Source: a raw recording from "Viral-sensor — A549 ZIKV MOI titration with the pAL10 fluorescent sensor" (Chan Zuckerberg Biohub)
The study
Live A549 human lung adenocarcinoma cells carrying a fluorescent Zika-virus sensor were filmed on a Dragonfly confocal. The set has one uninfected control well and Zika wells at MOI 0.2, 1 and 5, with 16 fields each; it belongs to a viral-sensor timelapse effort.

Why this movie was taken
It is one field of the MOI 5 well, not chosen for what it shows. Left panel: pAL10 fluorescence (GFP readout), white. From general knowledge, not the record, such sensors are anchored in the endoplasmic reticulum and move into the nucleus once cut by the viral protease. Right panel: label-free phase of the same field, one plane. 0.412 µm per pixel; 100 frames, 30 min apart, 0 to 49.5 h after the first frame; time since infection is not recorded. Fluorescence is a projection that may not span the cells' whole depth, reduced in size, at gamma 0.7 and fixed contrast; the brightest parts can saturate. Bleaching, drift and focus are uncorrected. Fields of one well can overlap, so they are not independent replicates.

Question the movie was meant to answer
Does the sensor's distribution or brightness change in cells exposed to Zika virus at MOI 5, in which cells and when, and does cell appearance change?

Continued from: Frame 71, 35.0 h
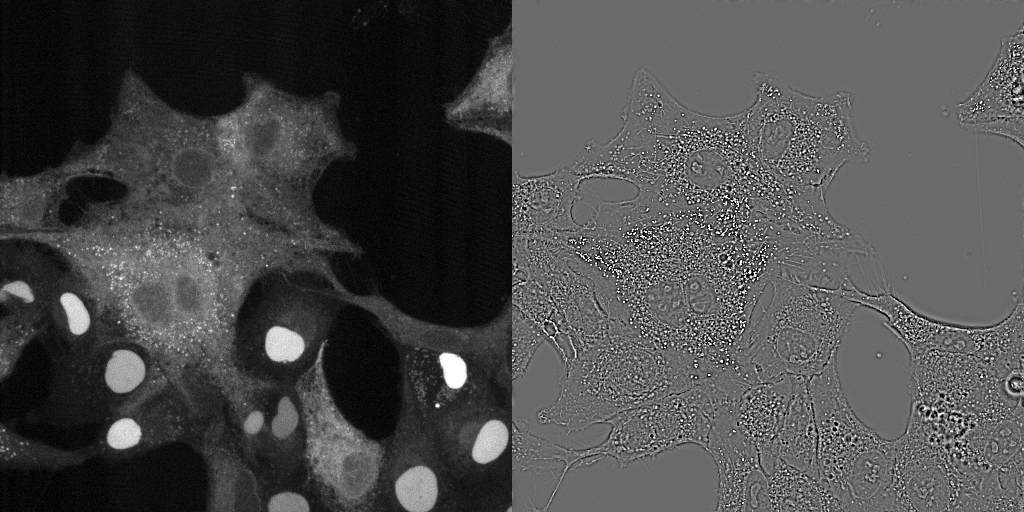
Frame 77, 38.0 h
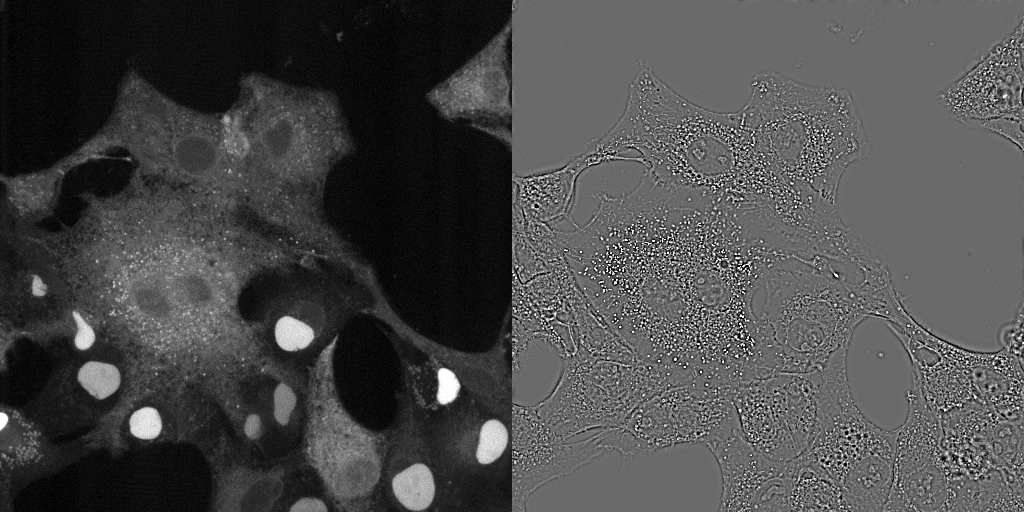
Viral protease activity has not visibly spread over these three hours. The large cell, the upper cells and the bright cell at the gap keep sensor-poor nuclei, even where they touch or overlap switched neighbours. They could be uninfected, or have replication or sensor cleavage too weak to detect. The large cell spreads further across its left neighbours, and its granules and sensor puncta disperse, so it remains motile.

The clearest change is in two switched cells beside it. The cupped nucleus at the left edge narrows to a crescent by 37 h and is a small, irregular body by 38 h, while its bean-shaped neighbour draws out into a teardrop. Both keep their sensor, so neither envelope has obviously ruptured. Squeezing by the advancing cell or cytoskeletal pulling could explain the teardrop; the shrinking nucleus could be turning edge-on or condensing before death, but its cell shows no clear rounding or blebbing.

At the right edge, the dead cell's refractile cluster becomes less sharply defined, perhaps as it breaks down or neighbours cover it.

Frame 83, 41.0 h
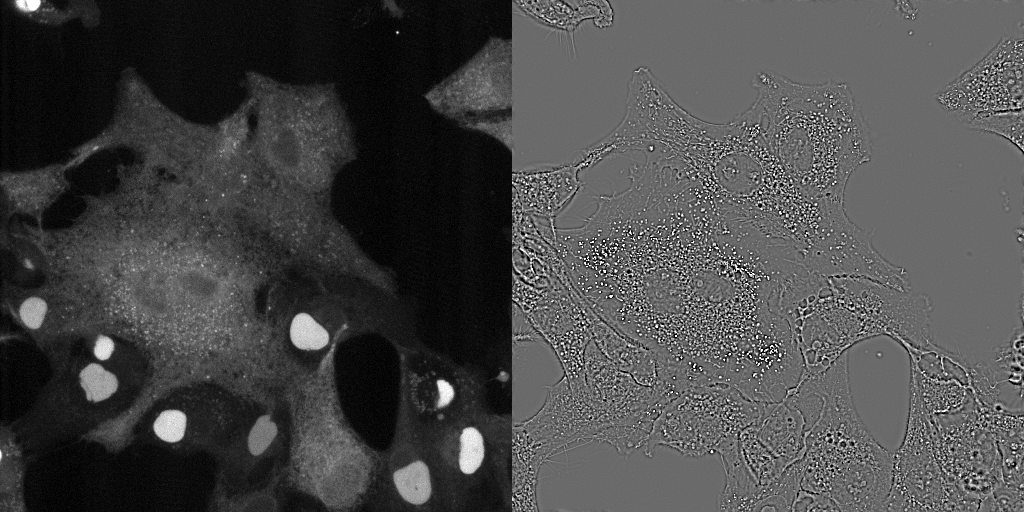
Another switched cell has probably died. The shrunken left-edge nucleus keeps its sensor until 39 h, then loses nearly all of it by 39.5 h as a rounded body appears there in phase. At 41 h only a faint speck lies within a dim, oval cell. Mitosis should have filled the rounded cell with sensor, so loss through a ruptured membrane fits better. The earlier shrinkage was therefore probably condensation before death rather than a nucleus turning edge-on; Zika remains a plausible but unproven cause.

The compact, granular switched cell near the bright cell at the gap also loses its nuclear signal, but gradually. Its already small nucleus nearly blurs out at 38.5 h, is small and dim at 39 to 39.5 h, and is gone by 40 h, while its granular body persists between its neighbours. Sensor could be leaking from a dying cell, or the nucleus could have moved out of the imaged depth.

The teardrop nucleus retracts its tail by 40.5 h and becomes compact and round. Released pulling could explain this, but its small size may also signal condensation. Its larger neighbour becomes lobed, and the punctate right-edge cell's nucleus cups a rounded, sensor-poor region, possibly viral membranes or a vacuole.

The large cell extends a process to the lower gap while its nuclei stay sensor-poor. Another switched cell migrates in from the left, already sensor-rich, so no new switch is evident.

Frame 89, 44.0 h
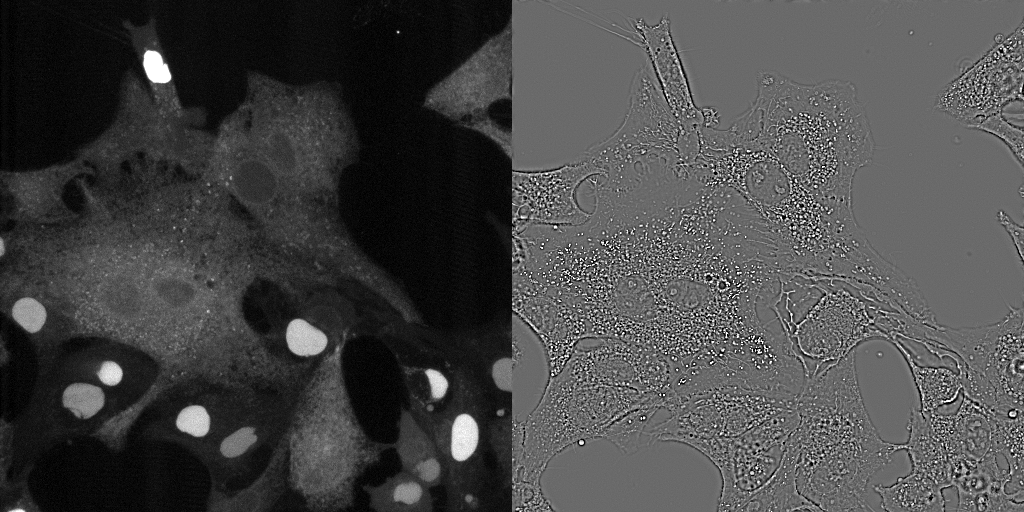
Another switched cell divides, so even late in the recording cleaved sensor, and presumably infection, does not block mitosis. The nucleus of the cell to the right of the gap's lower end is filled with sensor at 41 h but has vanished by 41.5 h, as sensor spreads evenly through the narrowing cell. The cell rounds up by 42.5 h, two bodies lie apart by 43.5 h, and by 44 h both contain sensor-rich areas, one brighter. Envelope breakdown followed by re-import explains this; unlike in the dying cells, the sensor was retained.

A very bright switched cell crawls in from the top, trailing retraction fibres, and reaches the upper cells by 43.5 to 44 h. One upper cell's nucleus emerges sensor-poor from 42 h, as overlying ER clears. The large cell also stays uncut, its puncta becoming fainter.

The small former teardrop nucleus remains compact but intact, and its lobed neighbour smooths, so neither progresses to visible death. The cupped right-edge nucleus also keeps its sensor.

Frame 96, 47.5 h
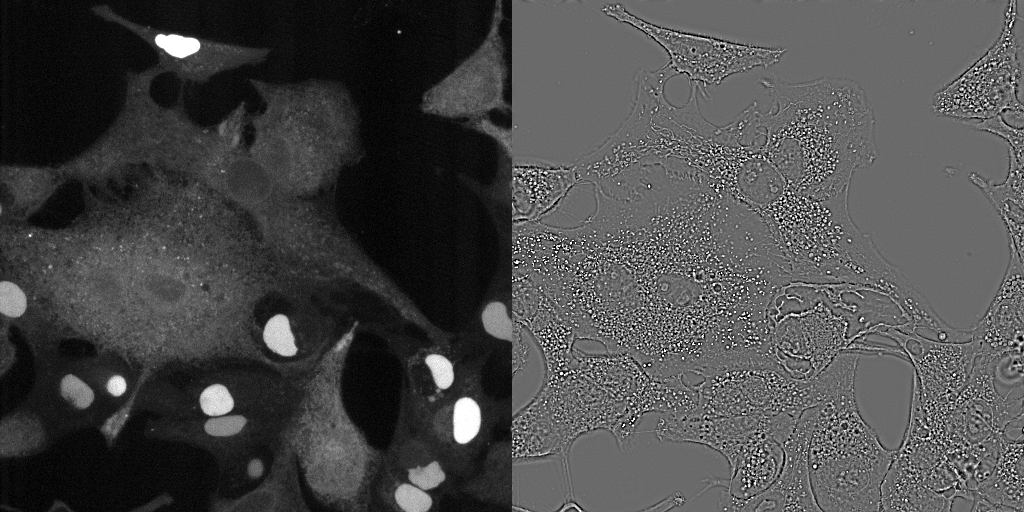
The late division to the right of the gap is now finishing. By about 46.5 h both daughters have well-filled nuclei while their cytoplasm fades, as expected when rebuilt envelopes re-import cleaved sensor. The lower nucleus is smooth, but the upper one is somewhat dimmer and stays angular, with small bits along its edge. It may have re-formed unevenly, or may simply be folded.

The very bright cell at the top pulls in its tail and contracts by 44.5 h, and its nuclear sensor shrinks to a small spot, but the cytoplasm does not brighten as it would in rupture or mitosis. By 45 h the nucleus is bright again and lobed, and the cell spreads sideways, so the contracting cell probably lifted its nucleus partly out of the imaged depth.

The nucleus beside the gap indents again but keeps its sensor. Small sensor-bright bodies lie below the cupped right-edge nucleus, perhaps nuclear blebs or aggregates. A small nuclear spot returns at 47.5 h in the compact granular lower cell, which appears to be the one whose nuclear signal faded out by 40 h. The old shrunken nucleus coming back into the imaged depth is therefore likelier than a new switch. The large and upper cells remain apparently uncut.

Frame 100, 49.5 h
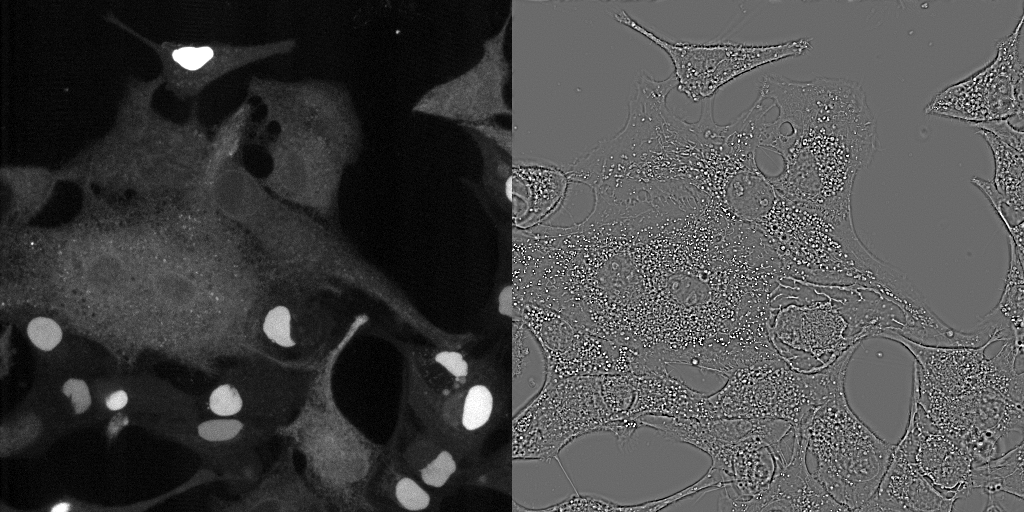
By the end of the recording, viral protease activity remains confined to a subset of cells. The large cell, the upper cells and the bright cell beside the gap still show no nuclear filling, even though many have touched switched neighbours for hours. They may be uninfected, or cleave too little sensor to detect. The small nuclear spot in the granular lower cell is still visible at 48 to 48.5 h and fades again by 49 h. That cell appears to have switched long before, so the fading says nothing about new cleavage; its shrunken nucleus may be moving through the imaged depth or losing sensor. Sensor-rich nuclei at the left, lower and right edges arrived already switched.

The cupped right-edge nucleus is the one visibly deteriorating. From 48.5 h larger sensor-filled bodies collect along its lower side, and by 49.5 h it is shorter and irregular. This favours nuclear blebbing or early fragmentation over cytoplasmic aggregates, but retained sensor argues against complete rupture, and death is not shown.

Elsewhere the cells remain motile: the upper cells open a gap by 48 h and partly bridge it again, while the bright cell beside the gap thins its process to a beaded strand that then thickens.

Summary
Uncut pAL10 probably sits in the ER. When Zika's NS2B-NS3 protease cuts it, the freed GFP part should enter the nucleus, so nuclear filling reports protease activity indirectly. Through 11 h the A549 cells divided and migrated with sensor-poor nuclei. Between about 12 and 13.5 h several right-edge, lower-left and lower central cells moved sensor into the nucleus almost together, and a spindle-shaped cell followed at about 18.5 to 19 h. Later sensor-rich cells mostly arrived already switched.

Switched cells stayed motile, and four appear to have divided, at about 21, 28 to 29.5, 29.5 to 31 and 41.5 to 43.5 h; the second was mostly out of view. Sensor spread through the cell as the nuclear envelope broke down, then refilled daughter nuclei. Two switched cells very probably died in view, at 33.5 to 35 h and around 39.5 h, when shrunken nuclei lost their sensor; another, partly hidden, probably died from 29 h. The large binucleate cell, the upper cells and the bright cell beside the gap showed no sustained switch by 49.5 h.

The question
The movie answers partly. Sensor distribution clearly changes in a subset of cells: nuclei are sensor-poor at 0 h, while filled and unfilled nuclei coexist at 19, 29.5, 38 and 49.5 h. Nuclear brightness rises while cytoplasm dims or stays level, so redistribution explains much of it; saturation and bleaching prevent measuring total sensor. In the frames compared, three uninfected fields keep sensor-poor nuclei, one MOI 0.2 field shows a single clear switch, and another MOI 5 field starts switching at about 11 to 12 h, so filling goes with virus exposure. Appearance changes less consistently: some switched nuclei are indented or condensed and some cells die, but granule-packed cells and occasional refractile bodies also occur without virus. Without an independent viral marker or the infection time, the movie cannot prove that Zika caused the deaths and nuclear shapes, when infection began, or that unswitched cells are uninfected.

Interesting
1. Cells with cleaved sensor can divide. Infection may leave the cell cycle running, and daughters inherit sensor cut earlier, so some filled nuclei may not report new cleavage. I am confident about division, less about infection. Test with a chromatin marker, NS3 or dsRNA staining of daughters, and a protease inhibitor added before mitosis.

2. Unswitched cells persist for hours beside switched neighbours. They may resist entry, cleave too little sensor, or be protected by interferon, which strongly restricts Zika in A549 cells [PMC7290589]. The persistence is clear, its cause unknown. Stain viral RNA and envelope protein, and report interferon signalling in single cells.

3. Some switched nuclei become cupped or horseshoe-shaped, and the two cells that died in view first had shrunken nuclei. In Zika-infected A549 cells, replication vesicles cluster on one side of the nucleus at the microtubule-organizing centre [PMC13288479]; such a body, or crowding, could indent nuclei, and shrinkage could precede lytic death. Confidence is moderate for shrinkage before death, low for a viral cause. Test with ER, NS3, centrosome and lamin labels, caspase and membrane-integrity dyes, and uninfected cells at matched density.

